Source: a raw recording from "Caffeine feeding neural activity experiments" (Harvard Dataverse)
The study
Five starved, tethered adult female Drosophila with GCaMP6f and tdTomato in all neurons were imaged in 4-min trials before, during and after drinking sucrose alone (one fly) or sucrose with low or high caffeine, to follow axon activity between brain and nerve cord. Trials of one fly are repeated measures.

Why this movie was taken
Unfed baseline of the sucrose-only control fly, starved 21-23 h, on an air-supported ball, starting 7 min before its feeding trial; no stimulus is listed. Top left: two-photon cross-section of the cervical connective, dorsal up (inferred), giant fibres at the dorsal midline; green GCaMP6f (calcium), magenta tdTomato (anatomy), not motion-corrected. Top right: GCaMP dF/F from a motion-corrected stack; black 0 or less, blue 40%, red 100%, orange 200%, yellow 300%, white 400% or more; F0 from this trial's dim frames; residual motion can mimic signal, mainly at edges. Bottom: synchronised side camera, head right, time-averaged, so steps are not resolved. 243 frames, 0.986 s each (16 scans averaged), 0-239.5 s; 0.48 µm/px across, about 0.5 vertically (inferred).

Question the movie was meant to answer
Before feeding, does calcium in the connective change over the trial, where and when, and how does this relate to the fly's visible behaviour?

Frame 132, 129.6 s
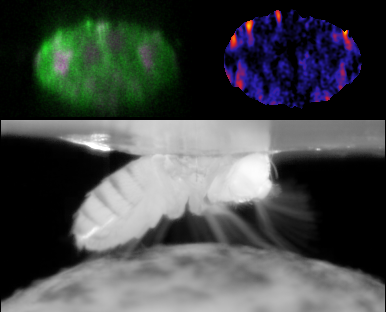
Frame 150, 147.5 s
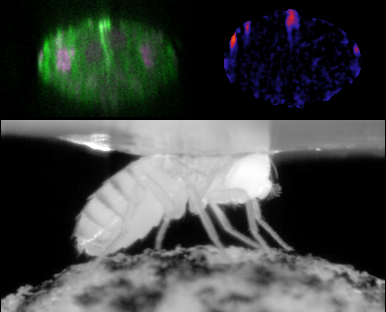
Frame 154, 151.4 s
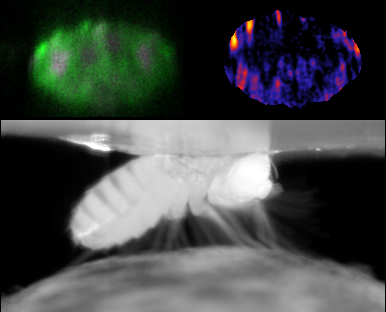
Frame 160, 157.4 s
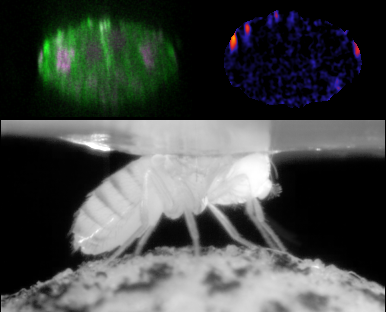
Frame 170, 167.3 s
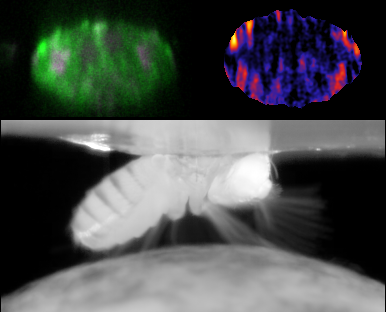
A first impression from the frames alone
A dorsal midline bundle is recruited in only some bouts, late within them, and outlasts the movement. Seen in frames: the midline streak is bright at 143.5 s and still near 100% at 147.5 s with legs planted and most other axons low, and is bright again at 204.9 s. It is weak at 136.6, 151.4 and 167.3 s although the legs move vigorously there too. GCaMP brightens without a matching tdTomato gain. Inference: it may mark a particular action, gait, bout duration or transition rather than walking in general. A stop signal is unlikely because it rises during movement and is faint at the stop at 170.2 s.

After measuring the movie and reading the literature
Midline axons join only some walking bouts
In one tethered fly, a thin strip of axons at the top midline of the nerve linking brain and body lit up strongly in about two thirds of its walking bouts before feeding and in fewer later, but what the strip responds to, and whether other flies show the same, could not be established.

When this unfed fly walks, most axons in its neck connective brighten together. The strip at the dorsal midline, between the dark giant fibres, follows less tightly. It peaked at 0.5 dF/F or more in 6 of 9 walking bouts and stayed at or below 0.4 in 3 of 9. Within one strong bout it sat at 0-12% for several seconds while a lateral axon rose to about 200%. Ball-motion history explains 58% of its variance and 76-91% for the other regions compared.

What counts against a strong claim comes first. In this movie the bout averages of the midline still follow whole-section activity (rho 0.87, n=9). The midline also correlates with tissue shift and, in moving frames, with tdTomato (0.64), so motion and the registered, one-second-averaged display shape part of the trace. They are unlikely to produce all of it: midline-on and midline-off frames have the same mean vertical shift but green/red ratios of 1.48 and 1.08, and the strip is still bright at frames 149-151 with tissue back in place. Averaging 16 scans could hide brief activity in the bouts called weak.

The first reading needs trimming. 'Late' is not a rule: one of the five strong bouts of a check peaks early. 'Outlasts the movement' is true after the 145 s stop, though one lateral axon is as bright at frame 150; decay is clearly slower than that axon's in 3 of 6 stops, similar in 2 and faster in 1. Calcium decay is enough for most of it.

Variable recruitment repeats in both later trials of this fly (strong in 4 of 21 and 6 of 13 bouts). It does not repeat in the one other fly that walked enough (rho 0.96 with whole activity, 7 bouts).

What separates the bouts was not found. A lowered abdomen and opposition to axons 5 um to the left looked consistent at first. With tissue shift and tdTomato controlled, both fail in the main movie; opposition survives in the two later trials and posture in one, borderline in the other. Ball speed, streak axis and proboscis extension did not explain it. Turning and backward walking stay open, because direction is not resolved.

The source averages non-locomotor periods and does not report this in passages read. Aymanns 2022 already shows walking bouts recruiting different descending subsets. What is left is a modest, one-fly case of that kind; cell type and cause are untested. Raw-rate ball tracking of these trials would decide.

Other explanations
1) Motion or registration shapes the trace: about 20% that it explains most of the selectivity. For: red correlates 0.64 in moving frames; shift correlations 0.35 and -0.32 in this movie and -0.29 in other5; the ROI touches the dorsal edge. Against: ratio 1.48 vs 1.08 at the same mean vertical shift; bright at frames 149-151 with tissue back in place (shift <=1.1 px, red 1.00-1.05, ratio 1.34-1.53).
2) Speed or overall drive: about 25%. For: bout-mean midline follows whole activity (rho 0.87, n=9) in this movie; ball blur saturates. Against: rho only 0.14 and 0.51 in the same fly's later trials; ball-blur speed unrelated in moving frames (-0.08, -0.10, -0.05); silence at 129-133 s.
3) A manoeuvre or posture (turning, backward walking, abdomen position): about 35%, untested for direction. The streak-axis fit found nothing (|rho| <=0.15) but returns mostly yaw and gives no sign. Posture is supported in 1-2 of 3 trials and not in the main movie.
4) Stop or rest signal: about 5%; it rises during movement and is weak at several stops.
5) Proboscis extension: about 3%; at rest, rho with a proboscis index is -0.10 (95 frames) and -0.14 (30 frames) in this fly. Frames 1-20 of other6 do have a slightly raised midline (0.15-0.24) with the proboscis out in those viewed.
6) Slow integrator of walking: about 10%; best kernel 4 s, R2 0.58.

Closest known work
Nearest: PMC9605690 (Aymanns 2022; passages opened). Same: coronal two-photon imaging of the connective; walking DNs throughout the dorsal connective; walking-bout trajectories diverge along two directions carried by different DN subsets, linked to turning; a few rest DNs near the giant fibres. Differs: DNs only, subsets on opposite sides. Left as new: only this midline bundle's partial coupling to walking, in one fly.
PMC10076225 (Chen 2023; opened): ascending neurons encode walking, rest, turning, grooming and proboscis extension; sparse lines; no such bundle in the passages read.
PMC6197219 (Chen 2018; opened): same preparation; dMAN and MDN activity; no link to this bundle.
PMC11446846 (opened): halting neurons and forward-speed neuron BDN2; different, not a halt signal here.
PMC12778575 (abstract only): steering DNs.
PMC9411199 (opened): source.

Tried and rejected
Abdomen posture and neighbour opposition as an explanation for the main movie: dropped after shift and tdTomato control. Bout-mean opposition is absent (rho +0.72, -0.02, -0.38). Ball rotation axis, streak orientation and foreleg blur in the main movie: no separation. Foreleg blur positive only in other6 (0.35, p 0.01); horizontal abdomen measure flips sign in other6 (-0.25 to -0.30). Exponential integration of ball motion: R2 0.58. Proboscis at rest: none. Isolated midline-edge flashes at rest in high-caffeine fly 2: no visible movement, at the mask edge, not pursued. Several behavioural variables were tried, so single p values near 0.01-0.05 are weak.

